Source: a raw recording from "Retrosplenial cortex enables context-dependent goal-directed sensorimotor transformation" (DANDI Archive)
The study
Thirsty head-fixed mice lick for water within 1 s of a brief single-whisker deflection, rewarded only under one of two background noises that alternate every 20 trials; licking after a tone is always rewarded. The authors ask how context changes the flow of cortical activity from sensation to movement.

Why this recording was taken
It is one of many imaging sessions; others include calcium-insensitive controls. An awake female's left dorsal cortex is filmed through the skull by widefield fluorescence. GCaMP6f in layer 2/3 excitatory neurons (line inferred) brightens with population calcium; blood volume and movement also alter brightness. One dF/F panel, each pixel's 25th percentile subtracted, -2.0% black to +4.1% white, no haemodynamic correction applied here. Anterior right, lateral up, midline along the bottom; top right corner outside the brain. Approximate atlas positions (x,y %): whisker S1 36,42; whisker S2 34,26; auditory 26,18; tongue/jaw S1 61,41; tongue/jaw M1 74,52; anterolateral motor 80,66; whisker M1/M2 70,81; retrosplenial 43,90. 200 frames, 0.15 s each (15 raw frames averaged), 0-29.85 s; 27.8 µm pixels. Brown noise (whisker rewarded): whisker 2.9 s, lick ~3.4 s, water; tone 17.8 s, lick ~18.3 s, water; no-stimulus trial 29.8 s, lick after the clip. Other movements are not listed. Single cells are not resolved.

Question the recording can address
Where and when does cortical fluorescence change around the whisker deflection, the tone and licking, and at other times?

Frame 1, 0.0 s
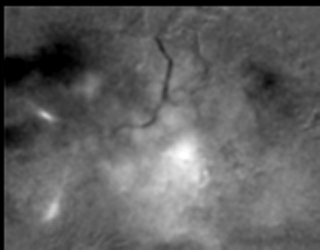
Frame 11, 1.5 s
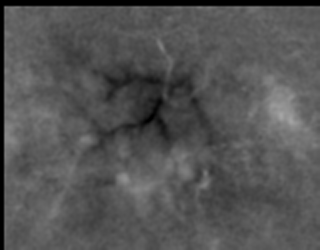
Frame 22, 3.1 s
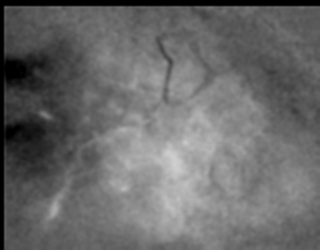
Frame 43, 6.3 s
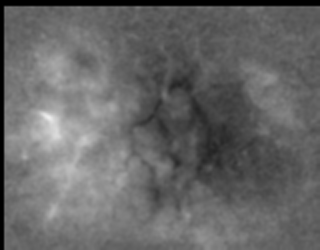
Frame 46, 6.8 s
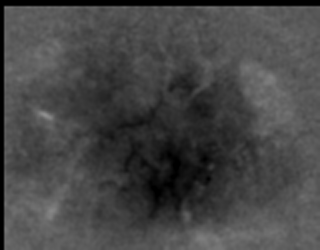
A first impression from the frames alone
Within many bursts the strongest activity moves from an anterior to a more posterior or medial population. The frames show an early focus nearer tongue/jaw S1, followed by a later peak further back or toward the midline, in several bursts: 0.0 to 0.8 s, 3.3 to 4.2 s, 11.7 to 12.2 s, 18.8 to 19.5 s, 22.9 to 23.9 s and 25.8 to 26.4 s. This happens with and without a listed stimulus. In the 14.8-15.3 s burst the anterior part fades first while the medial core stays in place. A repeated direction suggests an ordered body sequence (forelimb, then hindlimb or trunk) or a wave along horizontal connections (inference). The main alternative is vascular: arteries beside tongue/jaw S1 darken first, so anterior dimming could make the peak seem to travel back.

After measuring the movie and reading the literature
Backward drift without a detectable wave of onset
In one mouse's 30-second recording the brightest area of body-related cortex drifted backward in all nine bursts, but front and back usually lit up together and tended to fade unequally; the cause was not settled.

Two deciding tests could not be run: reflectance-based blood correction, and comparison with body video. The cause of the drift is therefore untested.

The reader saw the brightest part of medial parietal cortex move backward within many bursts. In this one clip that holds in nine of nine bursts, by 0.63 mm on average, beyond a circular-shift null. It does not depend on the clip's baseline subtraction: three other scalings also gave nine of nine. Averaging 15 raw frames cannot create a consistent direction, but it hides delays below about 0.1 s. The excerpt matters more: nine bursts in 30 s, one cut by the start. The medial component is weak, and the frames look like several fixed hot spots changing dominance rather than one sliding spot.

A slow wave or ordered body sequence predicts a later start at the back. In six of nine bursts both sites rose within 0.1 s; one had a late back and two an early back. The pooled lag was -0.002 s, and injected delays of 0.10-0.15 s were detected. The posterior site reached half-fall later in seven of nine and earlier in two, median 0.31 s. A second measure of the fall found no lag, so this is slower or less complete decline, not a shifted copy.

Blood is a plausible but unproven part. A vessel-darkness index maps onto an anterolateral territory, and removing it cuts the shift by 30-56%, while time-shifted indices barely do. One GFP dip after licking was deeper at the front. Against this, seven or eight of nine bursts still shift after removal and one shifts more; the difference leads the index by 0.3-0.45 s and the index is still low late in six of nine bursts; GFP bursts shift backward in only one of seven, and another GFP dip was deeper at the back. Longer activity in trunk or parietal cortex, for which cellular history and posture signals are reported (PMC13537763), could contribute; this is inference.

The drift does not generalise. It passes in one of four other calcium movies (RD057, three of four bursts, threshold-dependent) and not in this mouse's other session.

In the parts read, the source paper analyses the first 120 ms after stimuli, not bursts over seconds, and describes no haemodynamic correction. The nearest paper opened, PMC12119086, reports uneven blood-related signals over dorsal cortex. What is left is a small caution: a backward-moving focus in uncorrected widefield data need not mean a wave.

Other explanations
Slow travelling wave: about 5%. No pooled onset delay, with 0.10-0.15 s injected delays detected; one burst (74-86) has a 0.37 s late rise. A delay under about 0.1 s is untestable at 0.15 s frames.
Ordered limb then trunk movement: about 15%. Hot spots do swap (frames 1-4, 154-161) and centre of mass is later at TR in 8/9; body video was not available, so the deciding test was not run.
Longer posterior neural activity (posture, trunk or area A): 45% as contributor. Fits the residual shift and the lead over the vessel index; no direct test.
Blood only: about 10%. Fits the vessel map and one GFP dip; against it, GFP 1/7 and the residual shift.
Movement or display artefact as sole cause: about 10%. Vessel edges change in licking bursts and troughs clip, but bursts without a listed lick also shift and baseline choice does not remove it.

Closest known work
Nearest: PMC12119086 (opened, passages): blood-related GFP changes in mouse cortex can match sensor signals in size, are uneven over dorsal cortex and depend on behaviour. Same: uneven signals with behaviour. Left as new: only that one GCaMP clip shows a burst-by-burst backward centroid drift without a resolvable onset delay; whether blood causes it is untested.
PMC13537763 (opened, passages): area A and trunk S1 carry history sequences and relate to posture. Same: possible identity of the posterior patch. Different: cellular imaging, other tasks, no drift in the passages read.
PMC5328594 (opened, passages): spontaneous GCaMP motifs with FL, HL and trunk areas. Different: linked to single-neuron spikes.
PMC8055070 (abstract only): voltage waves in anaesthetised mice, heterogeneous directions.
PMC13313688 (source, opened in parts): early stimulus-evoked flow.

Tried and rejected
Raw peak position was too jumpy because of several hot spots and vessels. Centre-of-mass lags and full-trace correlation alone suggested a delay; separating rise from fall placed it mostly outside the onset. The pooled fall derivative did not reproduce the half-fall lag. The first vessel regression crashed and was redone. The per-pixel half-fall map was noisy. A rising/falling summary for the main movie was cut off and is not used.

